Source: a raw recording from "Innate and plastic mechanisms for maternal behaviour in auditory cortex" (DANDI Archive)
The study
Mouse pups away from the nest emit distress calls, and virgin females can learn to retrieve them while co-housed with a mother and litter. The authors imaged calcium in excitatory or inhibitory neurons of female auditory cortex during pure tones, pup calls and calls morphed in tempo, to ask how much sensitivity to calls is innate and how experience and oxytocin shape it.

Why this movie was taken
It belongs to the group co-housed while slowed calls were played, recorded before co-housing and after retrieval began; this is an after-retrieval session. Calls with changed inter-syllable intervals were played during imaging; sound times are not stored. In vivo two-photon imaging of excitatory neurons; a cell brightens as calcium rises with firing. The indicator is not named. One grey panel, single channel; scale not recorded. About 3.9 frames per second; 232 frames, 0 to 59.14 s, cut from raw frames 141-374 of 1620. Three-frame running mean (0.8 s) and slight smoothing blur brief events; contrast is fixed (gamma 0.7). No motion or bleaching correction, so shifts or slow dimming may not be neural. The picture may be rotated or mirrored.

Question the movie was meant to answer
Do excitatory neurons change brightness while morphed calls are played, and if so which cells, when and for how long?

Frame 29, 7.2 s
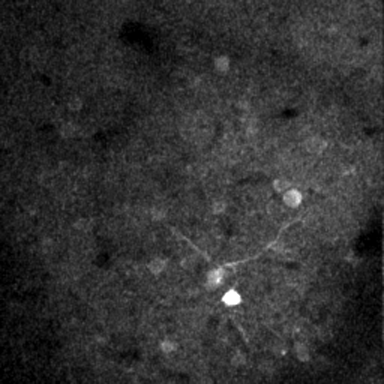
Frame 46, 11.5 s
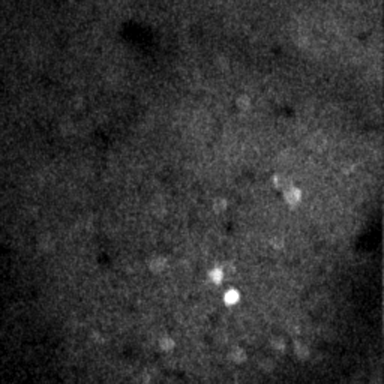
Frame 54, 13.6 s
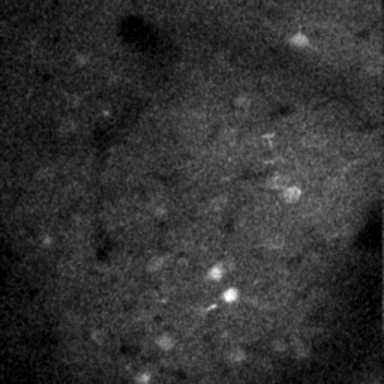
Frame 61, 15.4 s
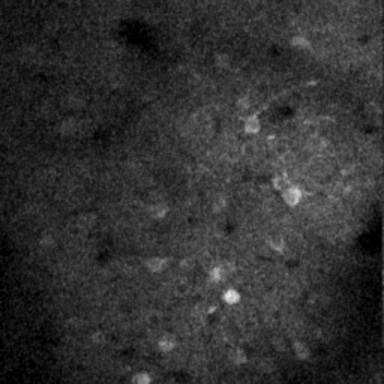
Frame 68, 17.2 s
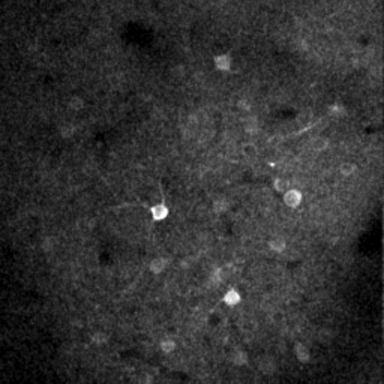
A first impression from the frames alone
One excitatory neuron bursts once per about 10 s, as if locked to an external clock. Frames show soma and curving dendrite brightening at about 5.1, 14.9, 25.1, 35.8, 45.8 and 56.6 s (intervals 9.7-10.8 s). In raw frame numbers, all six onsets fall within about 0-3 frames of multiples of 40. My earlier comparison found the same grid in a second after-retrieval recording, but only about half of the bursts on it in a baseline recording. A spontaneous rhythm would be unlikely to keep one phase across separate recordings, so a stimulus repeated every 40 frames is the likeliest driver (inference). A cell answering nearly every trial is notable among sparse, irregular neighbours. The change from half to all trials could reflect experience, but the stimuli also differ.

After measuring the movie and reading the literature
Auditory neuron fires once per likely sound trial
One excitatory neuron in a mouse's auditory cortex lit up at the same point of a 10.24-second cycle in 12 of 12 cycles seen after she began retrieving pups and 4 of 6 before, as expected if it answers played pup calls, although the sound times themselves are not stored.

What was not tested comes first. Sound times are not stored, there are no silent trials, only 6 of about 40 trials per recording are available, and the source Methods could not be opened. The sound as cause is therefore inferred.

SEEN. One cell, soma and curving dendrite, is dark between six brightenings. All six begin 0-2 frames after a multiple of 40 raw frames; they peak at 1.1-2.2 dF/F and last about 2 s. Motion is not grid-locked, and surrounding neuropil rises about 4% against about 120% in the cell. The 3-frame running mean blurs onsets by about a frame but cannot make this period.

The same cell was found in two other recordings of this mouse. Using a grid window fixed from the first movie, its rises fell inside 6 of 6 times in the second post-retrieval recording (p=3e-5) and 4 of 5 times at baseline (p=0.004). It answered 12 of 12 grid times after retrieval and 4 of 6 before.

INFERRED. A 40-frame trial, 10.24 s, started with acquisition, with one playback each, explains these facts. A free-running rhythm is harder to reconcile: phase agreement across all three recordings has p=0.0055 under that null. The two post-retrieval recordings alone do not exclude it (p=0.083). At baseline other cells share the grid (62 of 124 events in a window expected to hold 25), which supports a common external driver. All recording lengths equal 40n+20 frames.

AGAINST. In the main clip no other of 60 sites locked and pooled events did not favour the grid (23 of 94). Baseline fits a 60-frame period slightly better. In other mice the lock appeared in one of three, weakly: two NV58 cells, about p=0.05 after correction. I claim this for one cell in one mouse, not for excitatory neurons in general.

The experience claim fails. Four of six against twelve of twelve gives p=0.098, or 0.29 without an ambiguous trial; the stimuli differ; the baseline failures coincide with absent neuropil responses; and more of the field is grid-locked at baseline than afterwards.

The nearest paper opened, PMC7459331, shows sparse, trial-by-trial reliable responders in trained mouse auditory cortex; PMC4073926 shows reliable responses to ultrasonic vocalizations in rat. The source abstract describes responses to morphed calls. What is left as new is mainly practical: the likely trial clock can be read from the cell. The observation is real, but biologically ordinary.

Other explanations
1) Spontaneous ~10 s rhythm: about 7%. For: regular intervals; phase match of the two post-retrieval recordings alone p=0.083. Against: three-recording p=0.0055, other baseline cells sharing the grid, silence between events. 2) Trial-locked non-sound cue (equipment noise, light) or sound-triggered movement/arousal: about 8%. For: not excludable without silent trials. Against: no grid-locked image motion, cell-specific response in the main movie. 3) Imaging artefact (motion, gain, neuropil bleed, running mean): under 1%. Neuropil is grid-locked, as the reader's refutation test feared, but over ten-fold weaker than the cell and local. 4) As an add-on to the sound response, experience raised this cell's reliability: about 8%; evidence above goes against it.

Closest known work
Nearest opened: PMC7459331 (passages): two-photon imaging in awake mouse A1; a sparse set (~5%) of L2/3 neurons gives trial-by-trial reliable burst responses to a trained sound, largely absent in untrained mice. Same: sparse, large (dF/F at or above 1), reliable responses among weak neighbours. Differs: broadband noise/chords, reward training, spikes verified; here pup-call morphs, co-housing, and a cell already responsive at baseline. Left as new: only the recovered 40-frame trial clock for these files and one more example cell. PMC4073926 (passages): many rat A1 neurons respond reliably to ultrasonic vocalizations, and stretched/compressed versions were tested; electrodes, male rats. PMC9347310 (passages): identified L2/3 excitatory neurons imaged across days; complex-sound responses more stable than tone responses. PMC8387235 (passages): same co-housing paradigm, auditory-cortex photometry and PVN recording; no such single cell in the passages seen. PMC7677212 (source; could not be opened). PMC5830453 (abstract only): Fos-based tagging and maternal plasticity of ultrasonic-call coding in mouse auditory cortex.

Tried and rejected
Grid-locked motion: not found. Neuropil bleed: too small. Free period scan: 40 wins in both post-retrieval clips, 60 slightly beats 40 at baseline (1.13 against 1.01). ROI census at phase 0 +/-1: best phase in 10 of 66, 8 of 64, 9 of 61 ROIs in NV57 (about 5 expected), 1 of 62, 4 of 69, 4 of 69 in other mice (about 5 expected). Event census in an 8-frame window: main 23/94, rec_15981125 31/118, baseline 62/124, NV58 13/46 (rank 1 of 40), NV65 2/15, NV32 15/91 against 20% expected. Amplitude follows nearby neuropil across trials in rec_15981125 (rho 1.0) and baseline (0.94) but not clearly in main (0.37, p=0.47), n=6 each. One relaxed-rule hit in NV65 at an image edge, driven by one trial, was discarded. Bright unlocked cells, e.g. (y 259, x 349), show that the detector also finds off-grid activity. Fixed MAD threshold failed in busier clips; a derivative detector replaced it.

